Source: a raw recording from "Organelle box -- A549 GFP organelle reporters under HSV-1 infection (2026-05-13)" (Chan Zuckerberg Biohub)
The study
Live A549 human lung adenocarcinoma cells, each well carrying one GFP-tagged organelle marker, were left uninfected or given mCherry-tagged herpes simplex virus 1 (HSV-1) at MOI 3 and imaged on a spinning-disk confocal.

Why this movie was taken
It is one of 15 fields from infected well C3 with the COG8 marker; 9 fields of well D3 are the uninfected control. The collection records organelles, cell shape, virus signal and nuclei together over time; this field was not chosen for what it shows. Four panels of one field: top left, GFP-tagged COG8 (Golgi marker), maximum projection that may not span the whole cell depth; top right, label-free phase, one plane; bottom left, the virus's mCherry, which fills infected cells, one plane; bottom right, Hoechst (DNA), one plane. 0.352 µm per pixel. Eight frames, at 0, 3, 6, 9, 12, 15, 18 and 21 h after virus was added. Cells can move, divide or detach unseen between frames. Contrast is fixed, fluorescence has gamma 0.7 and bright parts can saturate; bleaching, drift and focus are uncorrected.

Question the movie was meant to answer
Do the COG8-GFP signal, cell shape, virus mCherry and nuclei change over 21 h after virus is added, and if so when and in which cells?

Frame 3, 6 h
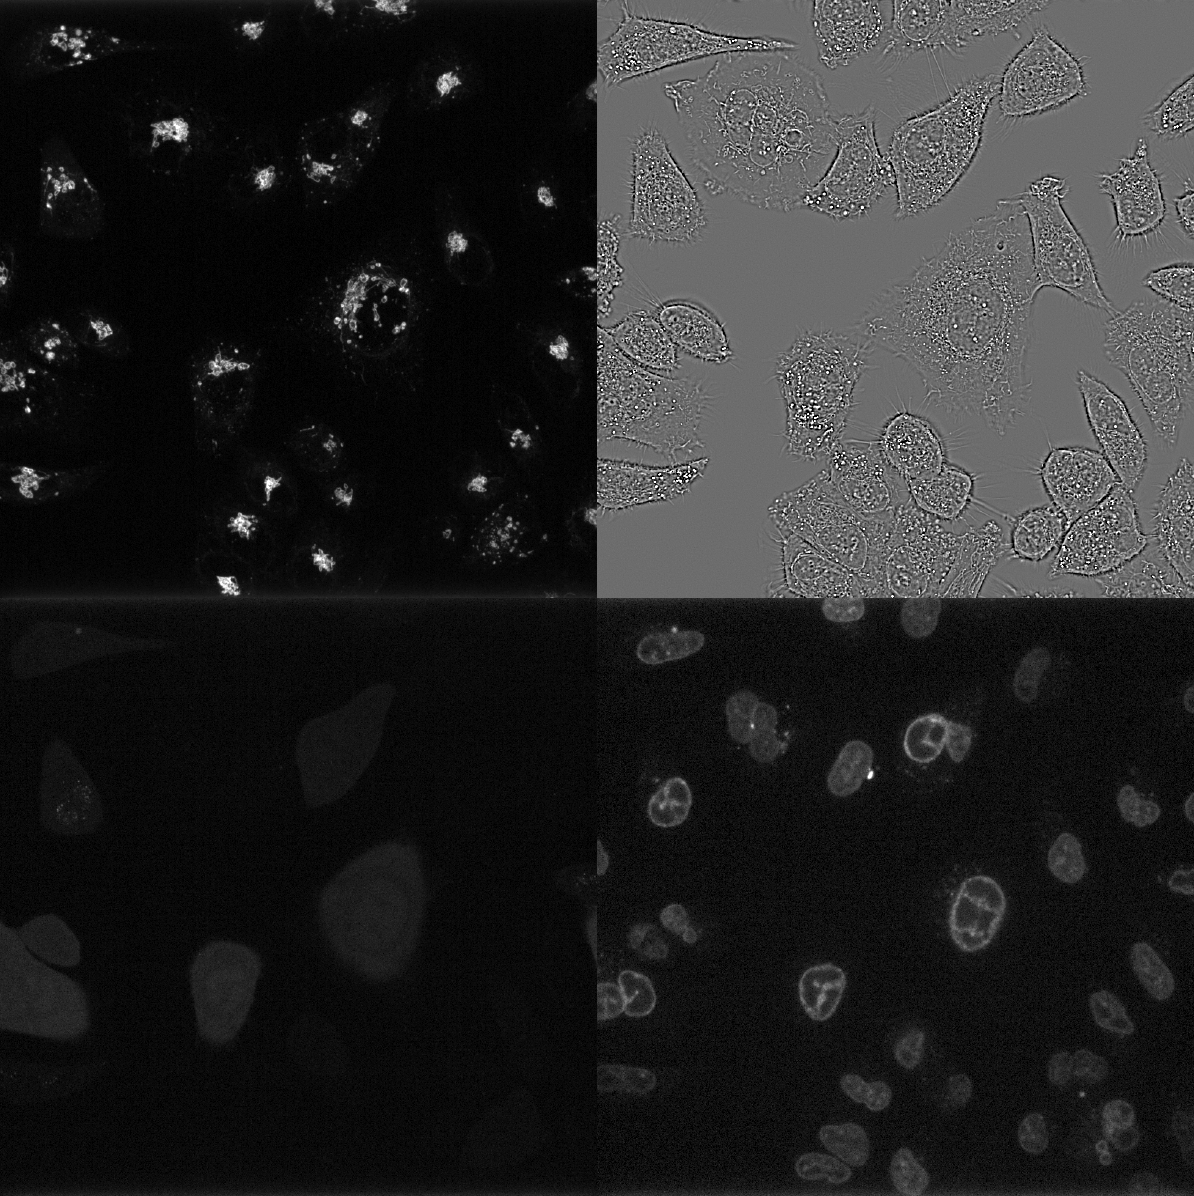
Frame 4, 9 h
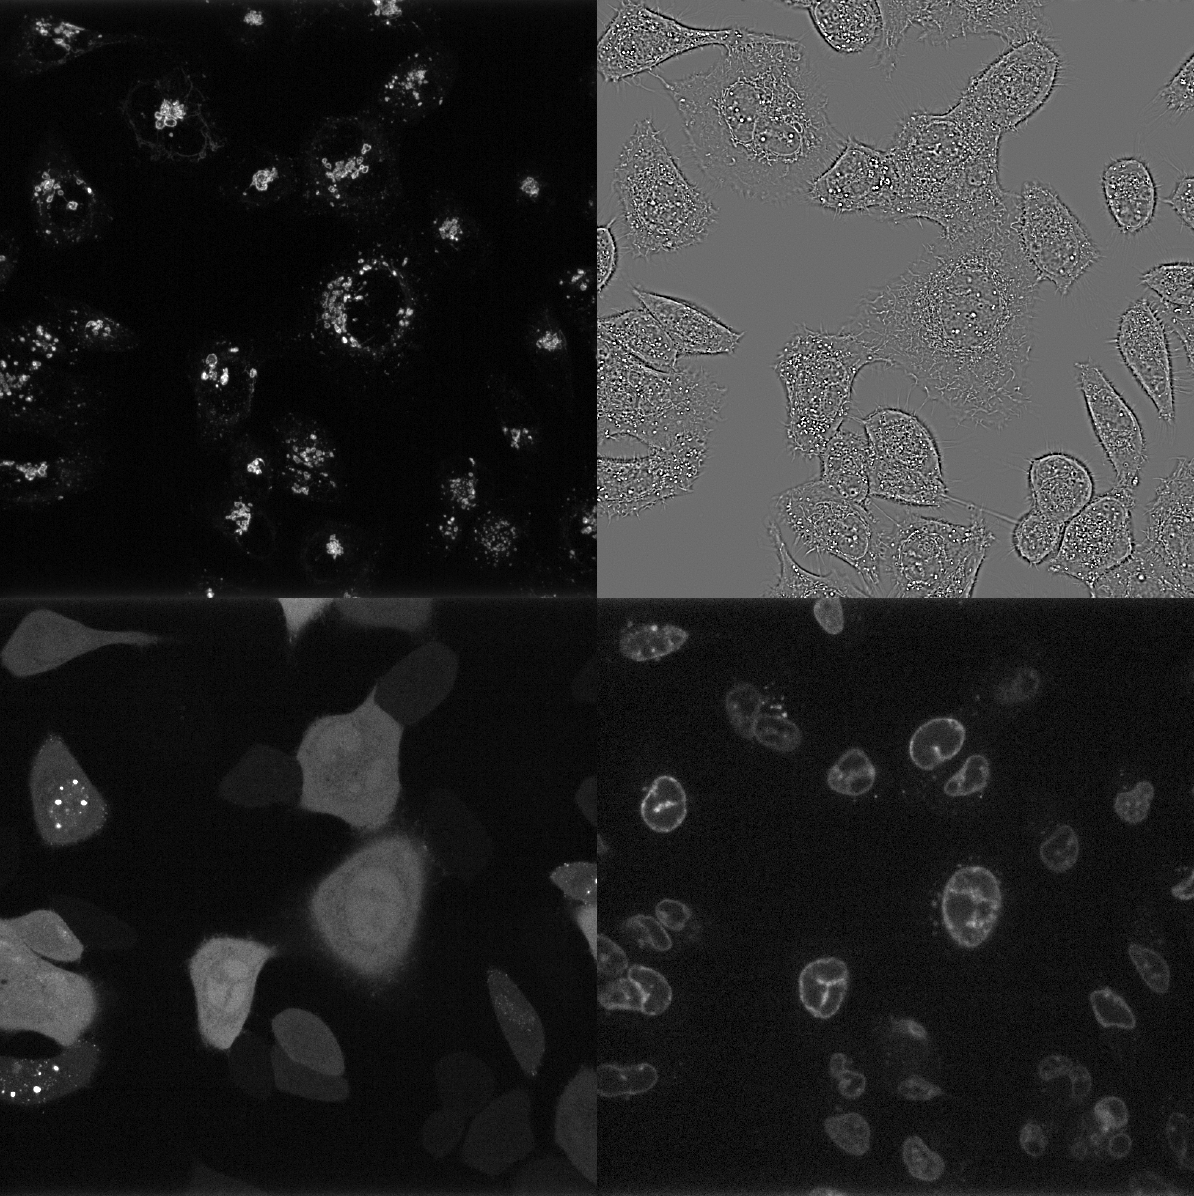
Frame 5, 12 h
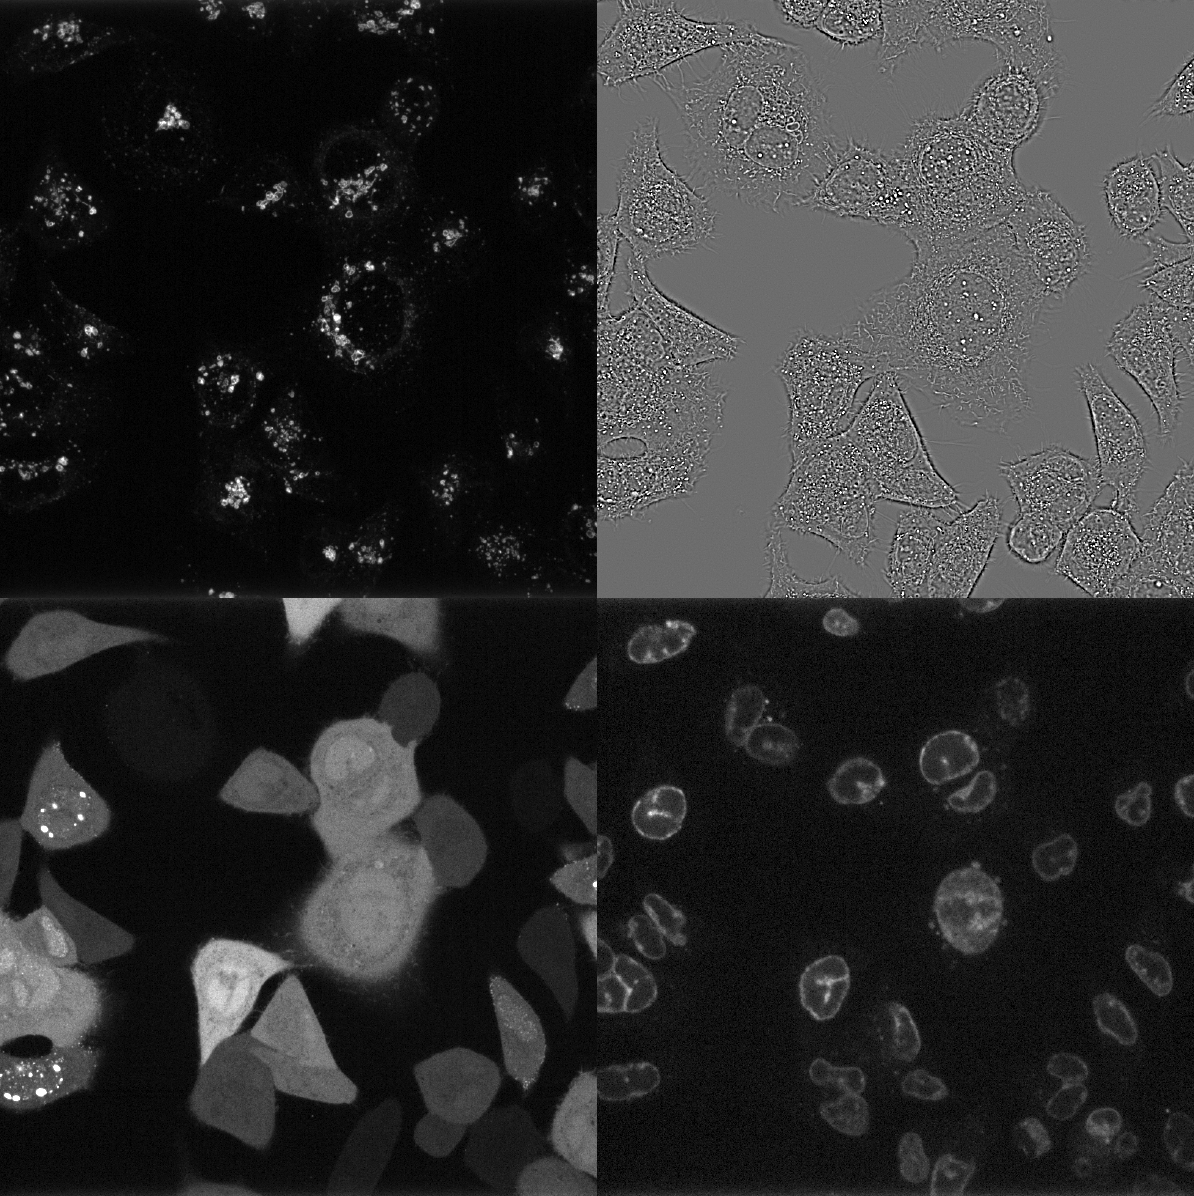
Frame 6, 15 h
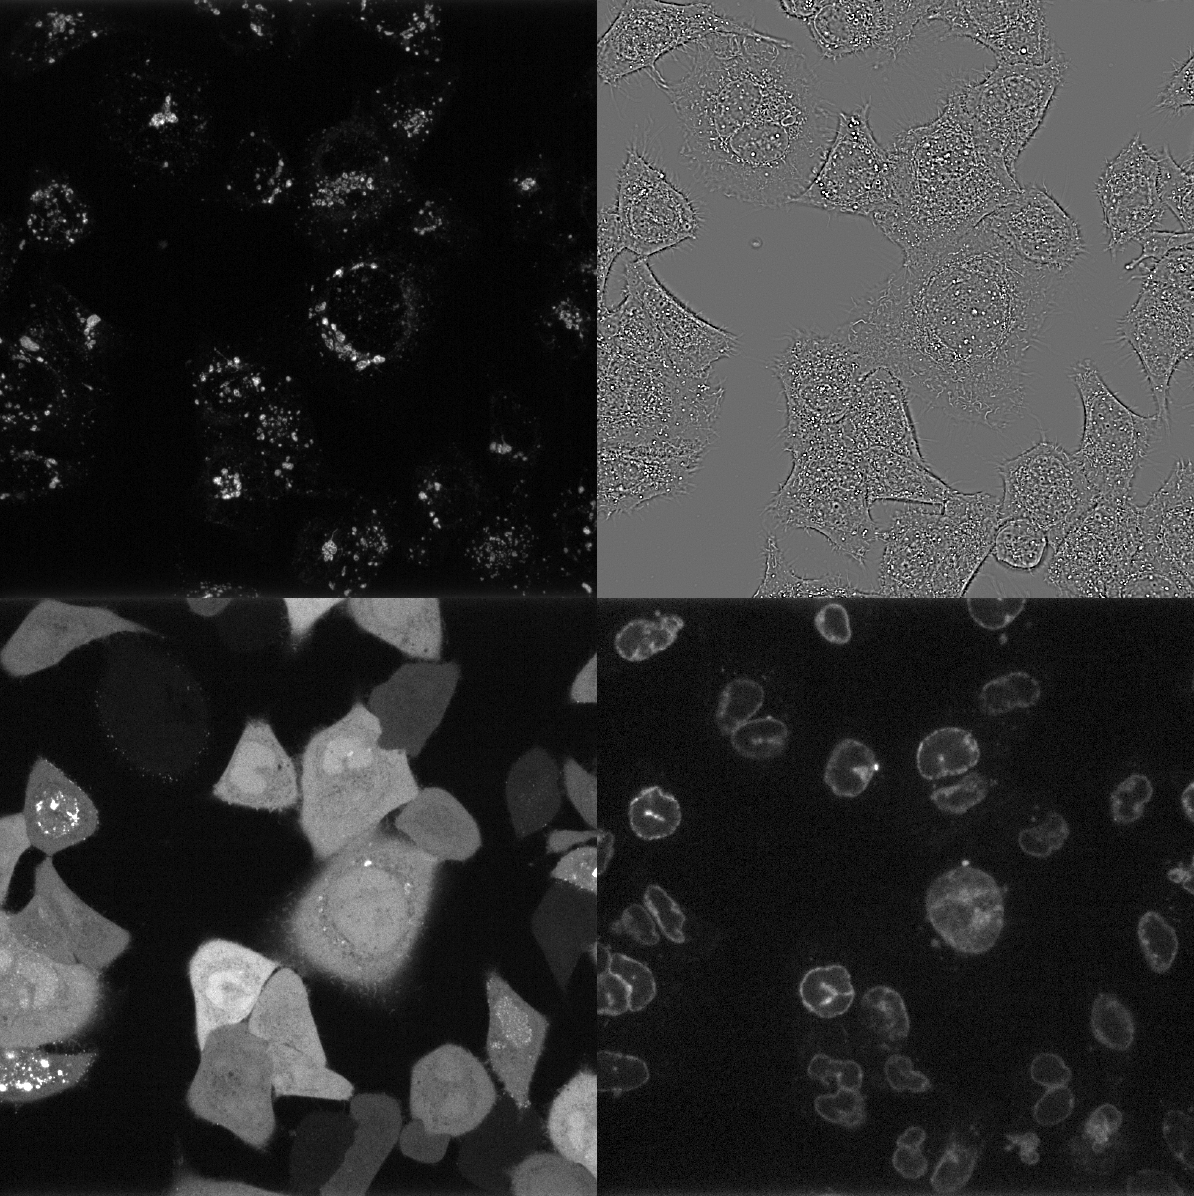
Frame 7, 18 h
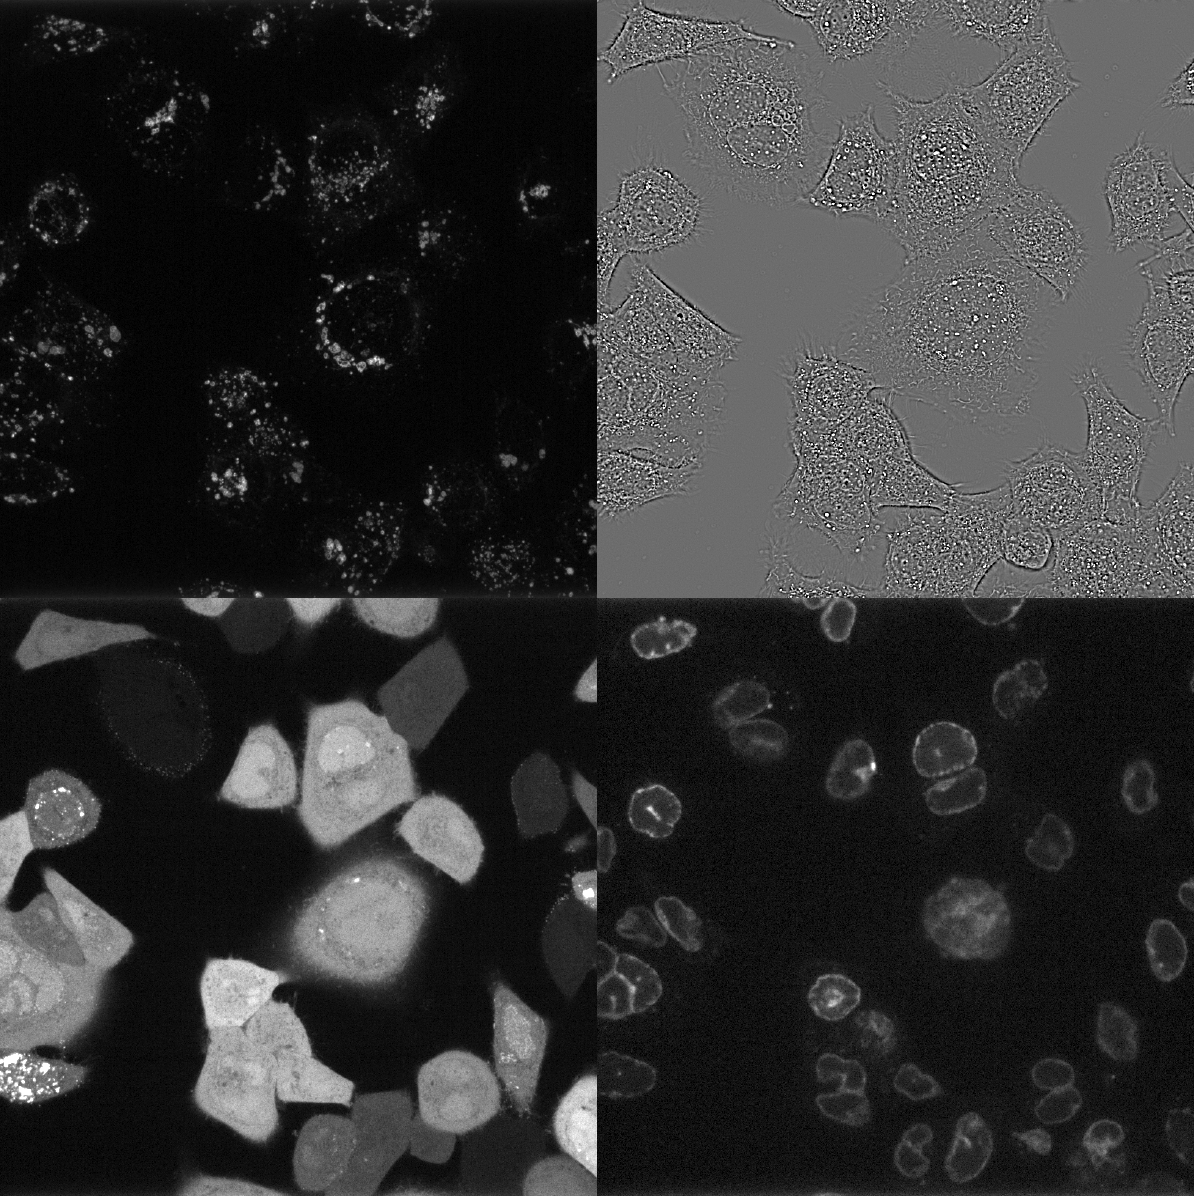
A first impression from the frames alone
A few cells gather mCherry into bright bodies that coarsen, become irregular and then reach the nuclear edge, while most cells stay diffuse. Seen: in the tapered cell, fine mCherry specks over the nucleus at 6 h become about five large round bodies at 9-12 h, many irregular ones at 15 h, a peripheral arc at 18 h and scattered spots at 21 h. The lower-left cell also fills with bright puncta. The tapered cell's diffuse mCherry stays lower than in neighbours that were bright by 12 h, and those neighbours have nuclear lobes but no comparable bodies. Known: HSV-1 capsid and other proteins can form nuclear assemblies, and nuclear capsids leave through the nuclear envelope. Inference: these cells may follow a different course, such as stalled assembly or condensates that harden, or may carry a variant genome whose mCherry product partitions differently. The few-to-many change is the reverse of simple coarsening, so disassembly or relocation is probably involved. The tag is unspecified and there is one focal plane.

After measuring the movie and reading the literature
Glowing viral clumps form inside some infected nuclei
In roughly a quarter of herpes-infected nuclei the virus's red label gathers into bright bodies while other infected cells stay evenly red, which most resembles the known clumping of fluorescently tagged viral shell protein, although the tag used here is not stated.

Stated first: the tests that would name these bodies (tag identity, staining, mCherry stacks) cannot be run, and the late break-up failed to hold across all measurements.

Herpes simplex virus builds its capsids in the nucleus. Here the virus's mCherry fills most infected cells evenly, but in some it also gathers in the nucleus. In the tapered left-edge cell the bodies lie inside the Hoechst rim and apart from COG8-GFP. By eye, grains at 6 h give way to a handful of large bodies at 9-12 h, irregular ones at 15 h, a ring at 18 h and specks at 21 h. Body signal rises from 10 to 182 arbitrary units by 15 h, then falls to 130, while its nuclear share falls to 0.71.

This is not rare. Foci were found in 20/67, 24/99, 27/112 and 30/109 mCherry-positive nuclei at 9, 12, 15 and 21 h, in four fields of one well. Stricter nuclear masks give 7/36 to 11/25, or 19-44%. Two control fields have none, now tested without requiring mCherry. Foci-bearing cells are not dimmer overall.

The time course is weaker than it looks. Among eleven cells chosen by eye, loss of small spots by 15 h appears in seven with a threshold tied to diffuse signal, but fixed thresholds largely remove it. The tapered cell's late rise in small spots holds at three thresholds of four. The second cell I had called clear is not supported, and a net move to the nuclear rim is not shown. The Hoechst edge is also blunter at 18-21 h, so a plane change remains possible.

The likeliest cause, inferred, is clumping of a tagged viral structural protein such as VP26. GFP-VP26 virus gives grainy and aggregated nuclei from about 6 h, thought to be dead-end products (PMC3432071). Against this, aggregate-bearing nuclei there reached 70% by 10 h, with no such rise here, and the record describes only mCherry filling cells. Both free-mCherry and mCherry-VP26 viruses exist (PMC11915863). Spot contrast fits two classes better than one, increasingly weakly with time; this permits, but does not show, a mixed stock. Cell-to-cell differences remain at least as likely.

What remains is a real, common nuclear pattern in one well, best read as a known tagging effect. Late dispersal would be new, but one cell in one plane does not establish it.

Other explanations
These address why cells differ and may combine with the best explanation.
1) Mixed virus population (tagged capsid plus free mCherry, or rearranged genomes), about 30%. For: two components fit spot contrast better than one at 9, 12, 15, 21 h (BIC gain 35.7, 24.1, 17.5, 9.3). Against: a skewed single class would also favour two components, the gain shrinks with time, intermediates exist, and MOI 3 should often mix genomes.
2) One virus with cell-to-cell differences in expression or stage, about 40%. For: intermediates; few foci+ in the dimmest third (3/23, 3/33, 4/37, 9/36). Against: in the upper two thirds equally bright cells either have or lack bodies.
3) Single plane misses bodies in other cells: can lower every count; about 10% as main cause. Untested, no mCherry stack.
4) Lysosomes or autofluorescence: under 3% for nuclear bodies (Hoechst rim; 0 control nuclei), possible for late cytoplasmic spots.
5) Bodies of a non-capsid tagged viral protein, or free mCherry trapped in viral bodies: about 25%, untested.

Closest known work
PMC3432071 (opened), nearest: fluorescent-VP26 HSV-1 makes nuclear aggregates from about 6 h, with 'grainy' and 'aggregate' classes; untagged and mRFP viruses make them later. Same: site, onset, appearance. Differs: known tag, fixed time points, mostly Vero, share rising to 70% by 10 h, no whole-cell-fill class. Left as new: only possible same-cell late dispersal, not established here.
PMC8673650 (opened in part): live Vero, VP26-mCherry plus Hoechst at 4, 8, 12 h; follows capsids, not large bodies.
PMC5977239 (opened in part): aggregates are reduced, not abolished, by monomeric tags; some tagged viruses revert to non-fluorescent.
PMC11915863 (opened in part): free-mCherry and mCherry-VP26 HSV-1 both exist.
PMC8123221, PMC9147375 (openings only): replication compartments as condensates.
PMC2346754: not in the open collection, so unread; it may show live behaviour.

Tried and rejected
Foci as a mark of dim cells: rejected. GFP bleed-through: rejected. 0 h specks as a virion tag: infected 17, 4, 2, 9 vs control 2, 8, so not above controls overall. Net rim shift: not shown. Coarsening by count: depends on threshold. My earlier statement that the late break-up is clear in a second cell: withdrawn. A check's foci summary is discarded (wrong column). A check returned nothing and was rerun as 37. Several tracked masks merge or jump (links up to 56 pixels), so those cells' counts are weak.
Could display or sampling create it? mCherry is one plane, not projected, so projection did not make the bodies; focus can change apparent number and rim position. Gamma was undone for measurement; saturation hides body size; 3 h gaps prevent following individual bodies. For the tapered cell, Hoechst edge sharpness was 0.43, 0.35, 0.42, 0.41, 0.31, 0.33 at 6-21 h, so it is lower at 18-21 h and a plane or focus change is not excluded.

